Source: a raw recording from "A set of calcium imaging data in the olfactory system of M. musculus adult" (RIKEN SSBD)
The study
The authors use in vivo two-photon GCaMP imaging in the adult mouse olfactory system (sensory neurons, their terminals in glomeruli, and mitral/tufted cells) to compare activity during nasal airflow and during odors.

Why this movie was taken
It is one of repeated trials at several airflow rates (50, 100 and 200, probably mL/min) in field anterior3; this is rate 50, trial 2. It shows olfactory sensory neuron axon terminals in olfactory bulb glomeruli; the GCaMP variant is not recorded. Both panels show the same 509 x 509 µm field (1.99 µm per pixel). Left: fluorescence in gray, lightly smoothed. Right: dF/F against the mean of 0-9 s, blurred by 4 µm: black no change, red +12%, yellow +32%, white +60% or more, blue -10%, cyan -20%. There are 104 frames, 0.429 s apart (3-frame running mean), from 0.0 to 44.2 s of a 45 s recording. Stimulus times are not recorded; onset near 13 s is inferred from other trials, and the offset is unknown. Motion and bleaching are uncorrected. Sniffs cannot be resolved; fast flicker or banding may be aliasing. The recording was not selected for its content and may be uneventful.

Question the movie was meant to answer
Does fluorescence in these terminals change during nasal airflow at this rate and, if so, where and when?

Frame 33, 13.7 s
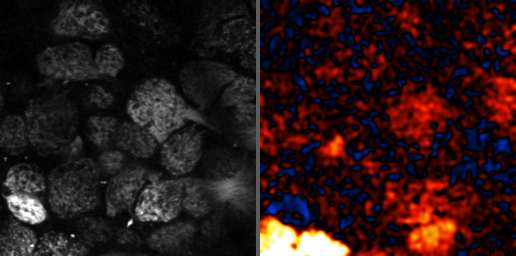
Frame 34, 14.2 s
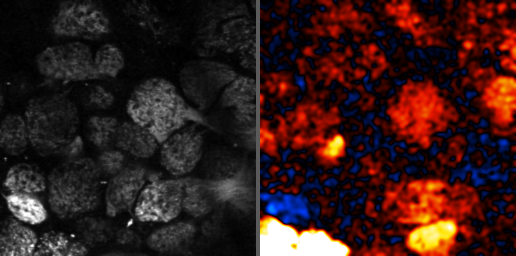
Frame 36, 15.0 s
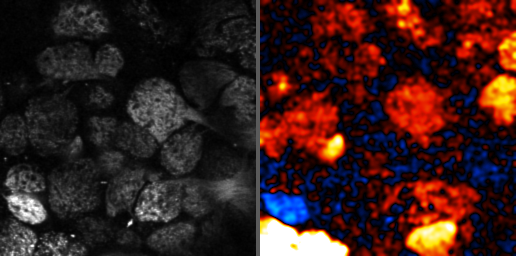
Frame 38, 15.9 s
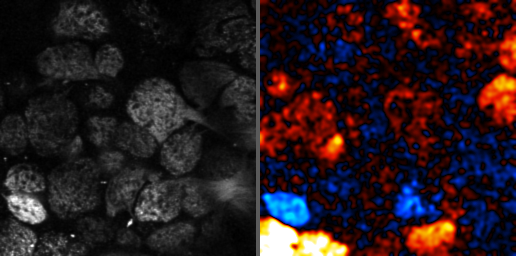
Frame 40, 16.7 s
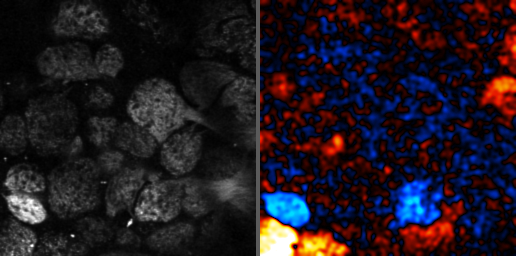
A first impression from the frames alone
One sensory input channel is suppressed for as long as the airflow probably lasts, with no rise first. Seen: this glomerulus dips by 13.7 s, about when its neighbours rise, deepens evenly to about -20% by 18.9-21.0 s, holds, then recovers from about 24 s to near rest by 27-30 s. It is the brightest glomerulus at rest. Established: GABA-B and dopamine D2 receptors inhibit these terminals, and sniffing can drive tonic input. Inference: airflow removes tonic calcium, through lateral presynaptic inhibition, hyperpolarised or quieter sensory neurons, or a change in sniffing. A decrease at the sensory input itself, starting with stimulus onset, is unusual and would make airflow a bidirectional signal. The early start argues against slow blood-volume absorption, and the even loss with sharp borders argues against tissue shift.

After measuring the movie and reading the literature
Nasal airflow dims one bright smell-input glomerulus
In one mouse, one brightly glowing cluster of smell-nerve endings dimmed for about ten seconds while neighbours brightened, in all six nasal-airflow recordings checked, and most in the single recording at the fastest flow; the cause is not known.

What cannot be tested comes first: these files hold no breathing trace, stimulus times, drugs, control dye or no-airflow movie, and all come from one field. The dimming below is seen; its cause is not.

In the olfactory bulb each glomerulus collects the axon endings of one type of olfactory sensory neuron. Air through the nose excites many of them. The first reader noticed that the brightest glomerulus, at lower left, dims instead. The pixels confirm it in 6 of 6 movies.

In the main movie it begins to fall at 13.7 s, one frame after its excited neighbour begins to rise, reaches -21%, and is back at rest by 30 s. No rise comes first, though one briefer than the running mean could be missed. Windows before the stimulus never fall below -3.3% in any movie. Unsaturated pixels, local background subtraction and re-alignment all keep the loss. It appears in the plain fluorescence panel, so the dF/F display did not make it.

The late loss is 20-23% at rate 50 (three movies), 27-28% at 100 (two) and 42% at 200 (one). The order with flow is consistent (permutation p = 1/60), but the top step rests on one movie. Recovery begins about when neighbour E2 falls, at 23.6-24.0 s in 6 of 6 movies, suggesting a ten-second stimulus.

Some measurements limit this. Texture correlation drops in both rate-100 movies, to 0.83 in one, so tissue movement contributes there. At rate 200 other tissue dims as well, by 14% over the nerve layer. A second glomerulus falls after a rise in five movies, so this is not the only suppressed channel. The clean case is rate 50, where texture and outline hardly change.

The likeliest cause is loss of standing drive from the nose: clean air clearing an odour, as proposed for clean-air glutamate decreases, or moving air quieting the neurons. Published basal activity depends on sensory neurons, but there airflow sustains it. Lateral presynaptic inhibition stays open: the trace is anticorrelated with neighbour E1 in 6 of 6 movies, weakly to moderately, yet at rate 50 the suppression outlasts most of the excitation of E2.

The source paper, probably Iwata and colleagues 2017, could not be read. The nearest opened paper, PMC8059884, reports clean-air decreases one step downstream; PMC7335155 reports odour inhibition in these terminals. What remains new is flow-graded suppression in sensory terminals, in one glomerulus. I judge it a robust observation of a known kind. Varying flow in odour-free and ambient-odour air, with GABA-B and D2 blockers, would decide the cause.

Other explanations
1. Odour washout (about 38%, part of the best reading). For: slow, flow-graded; clean-air glutamate decreases attributed to this kind of cause. Against: nothing measured; untestable here.
2. Lateral presynaptic inhibition, GABA-B or D2 (about 22%). For: next to the two most excited glomeruli; both effects grow with flow; within 13.7-32 s the trace is anticorrelated with E1 in 6 of 6 movies (r -0.24 to -0.58) and with E2 at rates 100 and 200 (-0.31 to -0.41). Against: with E2 at rate 50, r is -0.10 to +0.01; E2 falls from about +330 to +25% while suppression is near maximal; at 26 s 50_2 has more E1 (+36 vs +20%) but less suppression (-7 vs -15%) than 50_1. Slow transmitter action could weaken all of these. The neighbour above is less affected, but not untouched: -8.6, -1.4, -6.0, -5.3, +3.5, +1.7% for 50_1, 50_2, 50_4, 100_1, 100_4, 200_4. A cited study found presynaptic inhibition intraglomerular, not interglomerular.
3. Changed breathing or sniffing (about 10%): no trace, untestable.
4. Focus shift, blood absorption or pH as the main cause (about 7%). For: lower texture correlation at rate 100, and losses elsewhere in 200_4 and 100_1. Against: at rate 50 texture and outline nearly unchanged; the loss far exceeds other tissue. These may contribute at 100 and 200. pH is not excluded.
5. Display saturation or lateral motion as the cause (<2%): unsaturated pixels and re-alignment keep the loss.
6. Display processing. The dF/F baseline, blur and 3-frame mean could not produce it: it is in the left panel without the dF/F step. Blur from rising E1 would add signal, not remove it. The running mean can move onset by about one frame and hide a brief rise.

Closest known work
PMC8059884 (opened by passages), the closest: inhalation occasionally lowers glomerular glutamate signals, attributed to clean air. Same sign and stimulus class; sensor on mitral/tufted dendrites, phasic; no flow grading in passages read.
PMC7335155 (opened by passages): inhibitory responses in sensory-neuron glomeruli and cell bodies. Same compartment; stimulus is odour at constant 100 mL/min airflow.
PMC13116878 (opened by passages): glomerulus-specific basal activity, lowered by nose plugging or intranasal TTX; supports tonic activity, but the direction with airflow is opposite and the label is not terminal-specific.
PMC6597857 (opened by passages): clean-air suppression in tufted cells (21 of 231), postsynaptic.
PMC8578712 (opened by passages): GABA-B block changes gain of sensory input; mitral/tufted suppression persists.
PMC12506969 (opened by passages): airflow discrimination; no terminal suppression in passages read.
Inagaki et al. 2020: known through citations; not opened. PMC6596515 (Wu 2017) and PMC7744432 not available.
Left as new: sustained, onset-locked suppression in sensory terminals during airflow that deepens with flow, in one glomerulus; not found in print within these limits.

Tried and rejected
Rejected as the main cause: saturation, lateral drift, local background, and global tissue change. Not rejected as contributors: tissue movement in 100_1 and 100_4 and shared dimming in 200_4. My first version said texture was preserved without qualification; the matched test shows that this holds well only at rate 50. It also called the neighbour above little affected; it falls 5-9% in three of six movies. Fixed bright puncta were dropped as a stable reference because those near responding glomeruli changed by up to +26%. The near ring (-4 to -14%) probably contains blur from the glomerulus; a wider, darker ring was used in a check. Neither E1 nor E2 cleanly tracks the suppression, but the anticorrelation with E1 keeps lateral inhibition open. One listed movie, 100_3, was not opened (limit of five).

